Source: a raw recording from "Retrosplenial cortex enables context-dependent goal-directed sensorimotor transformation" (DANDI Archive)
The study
Thirsty head-fixed mice learn to lick for water within 1 s of a 3 ms deflection of one whisker, but only during one of two background noises, which alternate every 20 trials; licking after a 10 ms tone is always rewarded. The authors ask how context changes the flow of cortical activity from sensation to movement.

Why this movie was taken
It is one of many sessions imaging left dorsal cortex through the cleared skull, not chosen for its content. Awake female mouse RD052; GCaMP6f in layer 2/3 excitatory neurons (line inferred), brighter meaning more population calcium. Single cells are not resolved. One dF/F panel, grey from -3.1% (black) to +5.3% (white), relative to each pixel's 25th percentile. Anterior right, lateral up, midline along the bottom; the top right corner is outside the brain. Approximate positions (x, y %): whisker S1 (36,42), whisker S2 (34,26), auditory (26,18), tongue/jaw S1 (61,41), tongue/jaw M1 (74,52), anterolateral motor (80,66), whisker M1/M2 (70,81), retrosplenial (43,90). 200 frames, 0.15 s apart (15 raw frames averaged), smoothed. Pink noise (whisker rewarded): whisker at 2.9 and 13.2 s (first licks ~3.4, ~13.6 s), tone at 25.4 s (lick ~25.9 s), water each time. Other movements are unlisted; blood volume and motion are uncorrected.

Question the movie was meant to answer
Where and when does cortical fluorescence change around whisker, tone and licking events, and do the trials differ?

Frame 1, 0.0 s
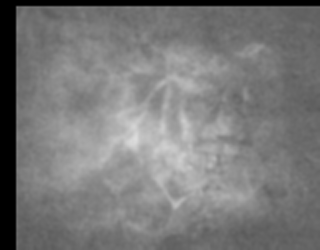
The dorsal cortex of this awake mouse is in an uneven spontaneous state, 2.9 s before the first whisker deflection. Calcium entering active layer 2/3 excitatory neurons brightens GCaMP6f, so each patch pools many cells and their processes, slower than the spikes themselves. From other work, a whisker deflection reaches whisker S1 and S2 through brainstem and thalamus; these areas project to whisker motor cortex, while anterolateral motor and tongue/jaw areas help plan and drive licking. A tone enters through auditory cortex, and licking and reward recruit much of the dorsal cortex. The experiment probes how that flow goes from sensation to lick. All three trials here fall in the whisker-rewarded noise, so they can compare whisker with tone trials but not the two contexts.

Fluorescence is moderately raised from the medial edge of whisker S1 across the central, probably limb, somatosensory cortex, with weaker signal toward tongue/jaw motor cortex and whisker motor cortex. Anterolateral motor and retrosplenial cortex stay nearer baseline. Unlisted body or whisker movement, or fluctuating arousal, could produce this pattern. The sharp branching lines follow surface vessels, so part of the brightness probably reflects blood volume or brain motion rather than spiking.

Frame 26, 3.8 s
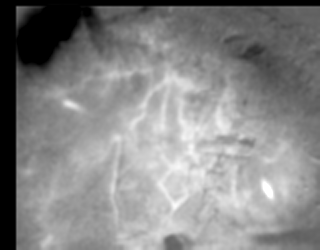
The cortex goes from patchy spontaneous activity, through a brief whisker response, to a broad change that mixes neuronal activity with movement. Before the deflection, posterior cortex dims by 1.2 s, and a band posteromedial to whisker S1 recovers by 2.5 s and fades again by 2.9 s, so the stimulus arrives on fluctuating activity. At 3.0 s, about 0.1 s after it, whisker S1 and S2 brighten most, by roughly 0.7-0.8%, while the brain is still in place. Sensory calcium therefore probably leads here, as in a related whisker task where these two areas respond first (PMC8285666).

At 3.15 s, still before the recorded lick, central somatosensory and frontal cortex rise in one step, together with sharpened vessels, so movement begins before the detected lick. Two bright streaks and a black posterolateral patch then grow to 3.8 s, with licking under way. The frontal rise, including anterolateral motor cortex, need not be calcium: a GFP mouse in this study brightens frontally in a similar way around licking. That mouse's limb cortex stays relatively dim, so the strong limb signal here is better evidence for neuronal firing. Whisker S1 no longer stands out.

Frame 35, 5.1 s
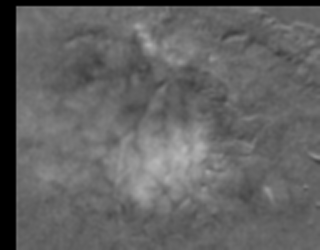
The cortex-wide response to the hit and first licks collapses, leaving a compact burst of activity in central, probably limb, somatosensory cortex. Limb cortex is already intensely active during the movement, with a saturated focus at about 4.05 s. The broad rise fades quickly from 4.5 to 4.7 s, including over anterolateral motor and tongue/jaw areas. The limb territory then brightens a second time, near 4.8 s, and is already weaker at 5.1 s. This rounded patch crosses vessel boundaries and peaks as the sharp vessels, streaks and black patch disappear, so it is probably mostly neuronal calcium. A paw or postural movement as the mouse settles could drive it, but limb movements are not listed.

The motion signs and broad rise vanish together, which strengthens the suspicion that brain movement inflated the earlier response. The surface arteries lose their bright contrast from about 4.2 s, roughly 1 s after movement began, and at 5.1 s lateral cortex around whisker S2 and part of whisker S1 dips slightly. Falling calcium and delayed blood inflow absorbing light probably both contribute.

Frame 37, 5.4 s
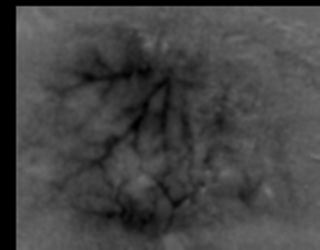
Blood volume is probably rising through the lateral and central cortex, while the limb-territory calcium burst dies away. Over 0.3 s, dark, filled branches spread from near whisker S2 across the edge of whisker S1 toward the midline, and a second dark zone forms beside retrosplenial cortex. Extra hemoglobin absorbs both excitation light and GCaMP fluorescence, so dilating surface vessels darken. In other work, active neurons and astrocytes trigger such dilation about a second later, which fits the broad hit response and the later limb burst, though arousal or movement could also drive it.

The tree-like, one-signed darkening argues against simple sideways brain motion, which would leave paired bright and dark edges, and supports the blood contribution suspected at 5.1 s. The limb patch shrinks to a faint posteromedial remnant, reflecting calcium decay plus absorption, so the darkness need not mean neuronal inhibition. Anterolateral motor cortex changes little.

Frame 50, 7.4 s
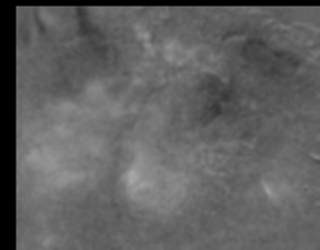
The delayed blood response peaks and clears, and posterior cortex then starts a new rise in activity with no listed trigger. The dark tree is widest at 5.7 s, about 0.9 s after the later of the two limb peaks and 2.5 s after movement began, both plausible delays for vessel dilation. Its branches converge laterally, so they are probably middle cerebral artery branches. They fade from 6.0 s, while a darker core within limb cortex lasts to 6.9 s. This core probably reflects blood in local small vessels fed by the earlier activity, perhaps with reduced calcium.

Against this clearing, a small spot at the posteromedial edge of limb cortex appears by about 6.4 s, and retrosplenial cortex rises briefly at 6.6 s. Posterior, probably visual and parietal, cortex brightens by 6.8 s, weakens slightly at 7.0 s and is still raised at 7.4 s, now with a rounded posteromedial patch. Their diffuse outlines suggest neuronal calcium, perhaps from movement or changing arousal. Fine ridges sharpen at 7.2 s and posterolateral dark streaks return, so renewed brain motion probably contributes.

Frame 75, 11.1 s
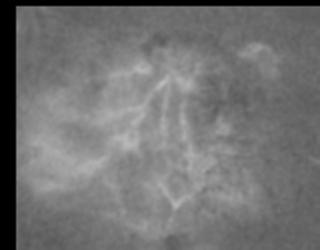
The cortex shows shifting spontaneous activity while its surface arteries return from their filled state to their resting level, all before the second whisker deflection. The posterior rise and posteromedial patch collapse by 8.0 s. Central and frontal areas then brighten by 8.6 s while posterior cortex stays low. A brief brain shift sharpens vessels at 8.7 s, and at 8.9 s limb cortex fires a compact, diffuse-edged burst with no listed cue, so task events are not needed to activate it. Posterior, probably visual, cortex follows at 9.3 s from a focal spot. Fluorescence is widespread at 9.9 s, concentrates in a well-bounded posterior territory by 10.5 s, and has weakened to a curved band by 11.1 s.

The lateral arterial tree that darkened near 5.7 s reappears as bright branches from 8.6 s. By about 9 s these stand out from neighbouring tissue about as much as they did before the first deflection, roughly 0.5%. The arteries have therefore probably recovered their resting width; resting vessels look bright because each pixel is compared with its own lower-quartile value. The posterior patch changes faster than the tree, so it is probably largely calcium. Motion streaks are mostly gone, consistent with quieter waking, although small movements remain possible.

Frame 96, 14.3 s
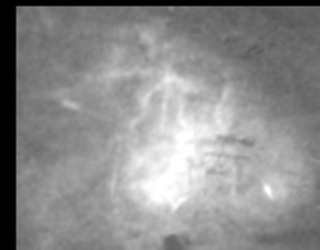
Whisker cortex is already becoming active when the second deflection arrives, and limb cortex then bursts before the first recorded lick. Earlier, the posterior wave dies and posterior cortex dips at 12.2 s, while a lateral patch behind whisker S2 briefly brightens. Whisker S1 rises from about 12.9 s, with a weaker rise in S2, so the two patches visible at 13.2 s mostly predate the deflection. They gain only about 0.2-0.3% in that step, within ordinary fluctuation. Self-generated whisking or internal activity could explain them; a sensory response may be added but cannot be separated.

From 13.35 s limb and frontal cortex jump in one step as vessels sharpen, so movement precedes the lick at about 13.6 s. By 13.5 s limb cortex is very bright while whisker S1 is falling. A GFP mouse in this study shows a comparable frontal rise, so the frontal part may be movement or blood rather than calcium. The limb signal intensifies again by 14.3 s, spreading toward tongue/jaw S1, probably with body movement, licking and reward. The black patch returns at 13.8 s but is gone at 14.3 s while limb cortex stays saturated, favouring a substantial calcium component there.

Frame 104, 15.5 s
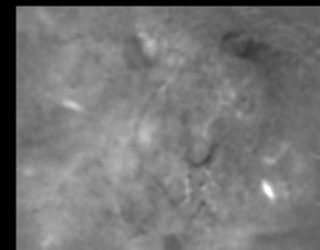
The limb-cortex burst ends while the mouse is probably still moving. The strong activity holds to 14.4 s, with its most intense part shifting toward tongue/jaw S1, then fades between 14.6 and 15.0 s, leaving moderate frontal signal. Movement signs (sharp vessel edges, streaks and, intermittently, the black posterolateral patch) return strongly at 14.4 s and persist to 15.3 s, outlasting the burst. That mismatch favours calcium for much of it: firing probably drops, and GCaMP6f falls as calcium is cleared. The frontal signal instead lasts as long as the brain stays displaced, so it may be mostly movement.

A small rounded patch appears by 14.8 s just posteromedial to whisker S1, brightens to about 15.3 s and weakens by 15.5 s. It is probably a local population driven by movement or touch, though trunk or limb input is a guess.

At 15.5 s the movement signs largely clear and limb cortex is only weakly raised. Limb activity here peaks about 1.1-1.2 s after the whisker, as did the 4.05 s peak in the first hit. That similar delay suits a stereotyped movement sequence around licking, though it does not identify the movement.

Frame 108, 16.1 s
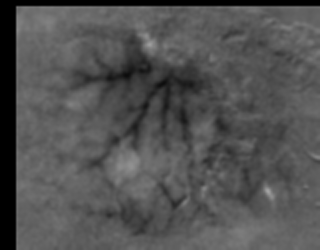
Blood volume probably rises again through the lateral arterial tree, while a brief second activation of limb cortex fades. At 15.6 s, just as the brain returns toward its resting position, the small patch near whisker S1 gives way to a stronger spot farther posteromedially, with milder brightening across central limb cortex until 15.8 s. The first hit ended the same way, at 4.8 s, so settling of a paw or the body could drive both. The shift itself could add to the change, but the rounded posteromedial spot persists to 16.1 s, favouring local calcium.

The lateral branches darken from 15.8 s, most steeply between 15.9 and 16.1 s, when darkness fills the same tree as after the first hit and spreads to vessels beside retrosplenial cortex. This repeat supports dilation, with added hemoglobin absorbing light and dimming the tissue between branches.

Marked darkening begins about 2.5 s after the whisker in both trials, and limb activity peaked about 1.1 s after it in both. The vessels could therefore follow the limb burst, the movement, or the whole hit, lick and reward response with its arousal; this timing does not separate them.

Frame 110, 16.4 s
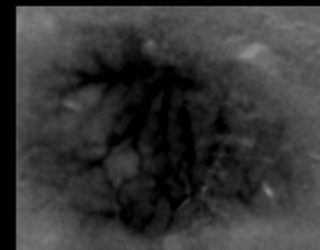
Blood filling of the lateral and central cortex probably accelerates, now hiding most of the calcium signal there. The arterial branches deepen steadily to 16.2 s, then broaden sharply into solid darkness by 16.4 s, and tissue between them dims too. Dilating surface arteries, with blood entering smaller vessels, would absorb light in this pattern. Retrosplenial cortex and the medial vessels beside it darken as well, by 1.5-2.7%; only the rim along the midline and the outermost posterolateral cortex stay near or slightly above baseline. GCaMP6f decay after the limb activity probably adds to the central loss, so the darkness does not show that neurons are silenced.

The posteromedial limb spot still stands out, but it has itself dimmed to about 1.6% below baseline. It may hold leftover calcium, or simply less blood than the vessels outlining it.

The last step is abrupt for dilation alone. A bright crescent appears at the anterolateral margin in the same step and streaks alter, so a small brain movement or shift in focus may exaggerate it.

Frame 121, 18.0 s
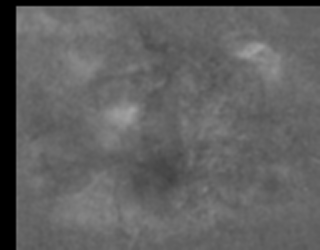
The second blood response probably peaks and clears, and whisker S1 then activates with no listed deflection. Darkness is deepest near 16.6 s, about 3.4 s after the whisker versus 2.8 s in the first hit, and even the limb spot is almost lost. By 17.0 s limb tissue partly recovers while the lateral arterial branches stay dark, then thin and fade through 17.7 s. That tissue rebound is fast for blood clearance alone, so renewed calcium or movement may contribute; frontal streaks vanish by 17.4 s, suggesting settling.

As the arteries fade, limb cortex darkens again from 17.1 to about 17.6 s and remains as a diffuse core at 17.7 s, repeating the earlier sequence. It shrinks by 18.0 s, so reduced calcium as well as small-vessel blood could explain it.

At 18.0 s a compact patch brightens in whisker S1, by almost 2% within 0.15 s, with weaker ones behind whisker S2 and in posteromedial cortex. The speed favours calcium. Self-generated whisking or spontaneous activity could drive this, but whisker movement is not recorded here.

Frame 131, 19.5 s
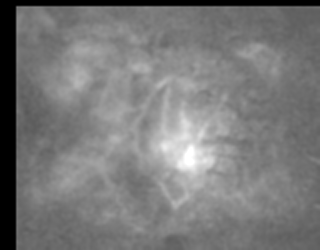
Spontaneous activity moves among sensory areas, then a strong calcium burst begins in limb cortex with no listed trigger. The whisker S1 patch fades by 18.5 s as a weak rise appears near tongue/jaw S1. Whisker S1 reactivates more broadly by 18.8 s, suggesting renewed whisking or internally generated activity. Posterior cortex brightens at 19.2 s and is weaker by 19.5 s. Patches behind whisker S2, at about the auditory position, peak at 19.4 s, so this lateral cortex can rise visibly without a listed tone.

Between 19.2 and 19.5 s a compact limb territory, medial to tongue/jaw S1, brightens to near white. It crosses vessel boundaries and rises too fast for blood clearance, favouring neuronal calcium, perhaps from a paw movement. The black posterolateral patch and streaks seen during earlier movement are absent, and the vessels stay in place.

The arterial branches brighten gradually from 18.8 s and by 19.5 s have regained the contrast they had before the first deflection. As after the first hit, this is probably arteries narrowing back to their resting width.

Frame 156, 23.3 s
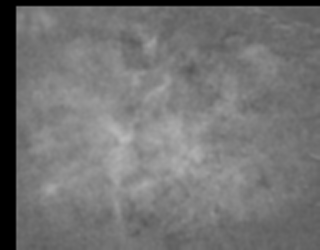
Limb cortex fires a burst as strong as that of the second hit without a listed stimulus or lick, so task events are not needed to trigger it. The 19.5 s burst is gone by 20.1 s, when posterior, probably visual, cortex rises broadly; the lateral cortex around the auditory position joins at about 20.6 s, and both fade by 21.3 s.

At 21.8 s vessels sharpen and limb and frontal cortex jump in the same step, as in both hits, so movement probably starts here; the black posterolateral patch appears only briefly, at 22.1 s. Whisker S1 and S2 then rise strongly, and by 22.5-22.7 s activity saturates the display across central limb cortex. The usual motion signs are fading by then, so calcium probably drives much of this focal burst, though motion may inflate the wider rise. An unlisted paw or postural movement, perhaps with whisking, is plausible, and similar movements could explain the limb bursts in both hits.

By 23.3 s this activity has collapsed. The arterial branches held their resting contrast through 22.6 s and have now lost it, with slight lateral darkening. The arteries are probably beginning to dilate, about 1 s after the movement began, although brain settling could contribute.

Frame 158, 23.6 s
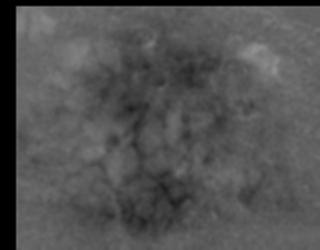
Blood is probably refilling the arteries over lateral and medial cortex, while the last calcium from the unlisted limb burst decays. Within 0.3 s the lateral branches across whisker S1 and S2 go from near baseline to dark. A second dark network spreads beside retrosplenial cortex, outlining paler islands of limb tissue that also dim. These are largely the vessels that darkened after both hits, here about 0.8–1 s after the strongest limb activity, which fits dilation adding absorbing hemoglobin.

No whisker deflection, lick or water is listed nearby, so reward and licking are not needed for this vascular response. This weakens the 16.1 s suggestion that it follows the whole hit; movement, arousal or the cortical burst itself could be enough. A faint patch at the anterolateral margin sharpens, so a small brain shift may contribute. If this darkening lasts, it could mask calcium signals around the tone at 25.4 s.

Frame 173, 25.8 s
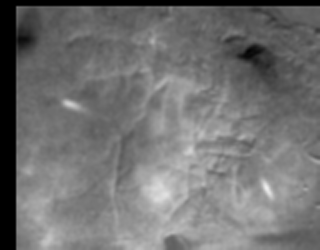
Blood filling probably peaks and clears before the tone, then limb and frontal cortex change as the mouse begins its tone response. Darkness is deepest near 24.0 s, in both arteries and the tissue between them, and has largely gone by 25.1 s, so the masking feared at 23.6 s is mostly avoided. The anterolateral crescent outlasts it, so a sustained brain shift does not by itself explain the darkening. A small posteromedial limb spot lasts from about 24.5 to 25.1 s, and retrosplenial cortex brightens briefly at 25.2 s, before the tone.

At 25.5 s, about 0.1 s after the tone, the auditory position shows no distinct rise, although about the same cortex rose by 1-2% without a tone at 19.4 and 20.6 s; GCaMP6f lag or poor sampling of this lateral edge could still hide a response. At 25.65 s, before the recorded lick at about 25.9 s, vessels sharpen as limb and frontal cortex step up, and by 25.8 s a rounded limb patch stands out while whisker S1 and S2 do not. Movement thus starts before the detected lick. A GFP mouse shows a similar early frontal rise around tone licking, so that part cannot be read as motor planning; the focal limb patch is better evidence for calcium, probably from a movement that the tone and whisker trials share.

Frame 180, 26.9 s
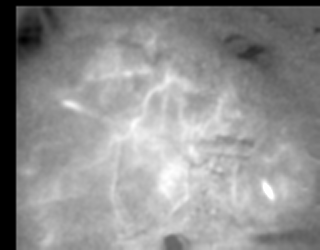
The mouse is now licking and collecting water, and activity moves quickly through limb, mouth and whisker territories. The limb patch seen at tone-response onset fades by 26.1 s. By 26.4 s, about 0.5 s after the first lick, a strong focus lights the medial border of tongue/jaw S1, probably from tongue and jaw touch or movement. It weakens as another patch peaks at the anteromedial edge of whisker S1 at 26.7 s, and limb cortex re-brightens by 26.9 s. Each focus changes within about 0.2-0.3 s while the brain stays displaced, favouring calcium, perhaps tracking successive mouth, whisker and limb movements.

Cortex between whisker S2 and auditory cortex also rises from 26.6 s, too late to be the direct tone response.

The arterial branches brighten steadily from 26.1 s and reach their usual resting contrast by about 26.5 s, some 2.5 s after the 24.0 s darkening. This is probably recovery from the dilation that followed the earlier unlisted burst rather than a tone effect. The black patch is largest at 26.1 s, varies, and shrinks by 26.7 s, so movement also contributes; the broad frontal rise may owe much to it.

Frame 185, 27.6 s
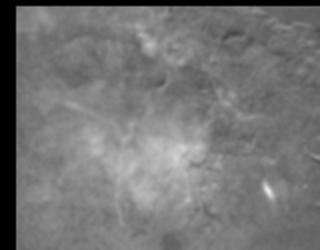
The broad movement-and-licking response ends, leaving activity mainly in limb cortex. The limb burst first moves anterolaterally to the border of tongue/jaw S1, nearly saturating there at 27.0 s, perhaps as one paw or mouth movement gives way to another. By 27.2 s this focus has faded while frontal cortex brightens, but vessel edges sharpen too, so motion may inflate that frontal rise. Most signal falls between 27.2 and 27.5 s. At 27.6 s frontal and tongue/jaw cortex are near baseline, yet limb cortex brightens again, diffusely and across vessel boundaries, favouring calcium. Both whisker hits also ended with a limb rise just as the brain returned to position (4.8 and 15.6 s), so a settling movement could explain all three.

The arteries lose their resting contrast from about 26.9 s, roughly 1.2 s after the movement began, and most steeply as several movement signs clear. Vessel dilation has probably begun, though the brain's return to position may exaggerate the change. Slight darkening near whisker S2 may be the same early blood inflow.

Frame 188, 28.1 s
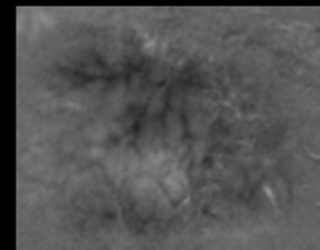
Blood is probably filling the lateral and medial arterial trees again, now after a tone trial, while the limb-cortex burst dies away. Branches behind whisker S2 darken first at 27.8 s. By 27.9 s darkness reaches branches across the edge of whisker S1 and a network beside retrosplenial cortex, and by 28.1 s several lateral branches stand out and frontal cortex dims mildly. Sharp edges along the anterolateral margin fade in that last step as the branches deepen, so brain motion is unlikely to be the main cause.

Darkening begins about 2.4 s after the tone, close to the 2.5 s after both whisker deflections, and about 0.8 s after the intense focus at 27.0 s. Shared licking, movement, arousal or cortical activity therefore explains it better than whisker input.

Limb cortex loses most of its signal by 27.9 s, then persists as pale islands between darkened vessels, probably residual or renewed calcium partly masked by blood.

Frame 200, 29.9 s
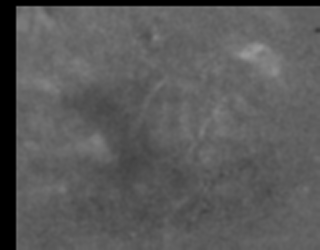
Blood filling after the tone trial probably peaks and clears within about a second, leaving the cortex near baseline as the recording ends. Arteries and the tissue between them darken sharply by 28.4 s and stay darkest to 28.7 s, 3.0–3.3 s after the tone, versus 2.8 and 3.4 s after the whisker hits. This again points to shared movement, arousal or licking rather than cue identity. The anterolateral crescent returns with the abrupt darkening but persists at 29.9 s, so a brain shift may sharpen the onset without explaining the whole episode.

By 28.9 s lateral branches fade while limb cortex stays dark and posterior cortex darkens late. Most signal recovers by 29.3 s, fast for blood clearance alone, so calcium or motion may contribute. A diffuse dark zone remains from the edge of whisker S1 into limb cortex, probably small-vessel blood, reduced calcium, or both. At 29.9 s a small patch brightens posteromedial to whisker S1, perhaps renewed spontaneous calcium.

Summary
Layer 2/3 excitatory populations in this awake cortex formed brief, shifting patches of calcium on a fluctuating background, mixed with blood-volume and motion signals. In the first whisker hit, whisker S1 and S2 rose at 3.0 s, then limb and frontal cortex in one step at 3.15 s with a brain shift, before the lick. In the second, whisker S1 was already rising from 12.9 s, before the deflection, and limb and frontal cortex jumped at 13.35 s. After the tone the same step came at 25.65 s, followed by foci near tongue/jaw S1 and whisker S1 to 27.0 s. Limb cortex peaked during movement (4.05, 14.3, 27.0 s) and rose again as each movement ended (4.8, 15.6, 27.6 s). It also burst without a listed cue (8.9, 19.5, 22.6 s), and posterior cortex activated between trials (9.3-10.5, 20.1 s). Arterial trees and nearby tissue darkened after each trial (deepest 5.7, 16.6, 28.4-28.7 s) and after the 22.6 s burst (24.0 s), probably through dilation, then returned to their resting brightness without a clear undershoot.

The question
The movie answers partly. The first hit best shows a sensation-to-movement order: whisker S1 and S2 about 0.1 s after the deflection, limb and frontal cortex 0.15 s later, both before the ~3.4 s lick. In the second hit the whisker patches mostly predate the stimulus, so it cannot confirm that order. The tone brings no distinct auditory rise at 25.5 s, although about the same cortex rises uncued at 19.4 and 20.6 s. Trials may therefore differ early, but all converge on one limb-frontal pattern that starts with movement, before the recorded lick. Its frontal part cannot be called calcium: a GFP mouse brightens there too around licking, whereas that mouse shows no comparable limb focus. Three rewarded trials, coarse timing, blood and motion prevent firm causal or cue-specific claims, and context cannot be compared.

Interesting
1. Limb cortex bursts with and without task events (4.05, 8.9, 14.3, 19.5, 22.6 s), and rebounds as the brain settles after all three trials. Unlisted paw or posture movements could drive them; confidence is high that activity rises, low about the cause. Paw video or limb EMG, with sensory mapping of the limb area, would test this.

2. In all three trials and the uncued 22.6 s burst, the same arteries start losing contrast about 1 s after movement begins and darken deeply later. A GFP mouse shows similar darkening after licking. Movement, arousal or cortical activity may therefore set vessel tone without reward or licking. Confidence in a blood contribution is high, but low in the trigger, and brain shift blurs the onset. Interleaved reflectance or hemoglobin-corrected imaging with pupil and body tracking could separate these.

3. Whisker S1 activates without a listed deflection at 18.0, 18.8 and 22.5 s, and just before the deflection at 13.2 s, suggesting self-generated whisking or internal activity. Confidence in the patches is moderate, low in their cause. Single-trial sensory responses need this background subtracted. Whisker video and catch trials aligned to the same background activity would test it.

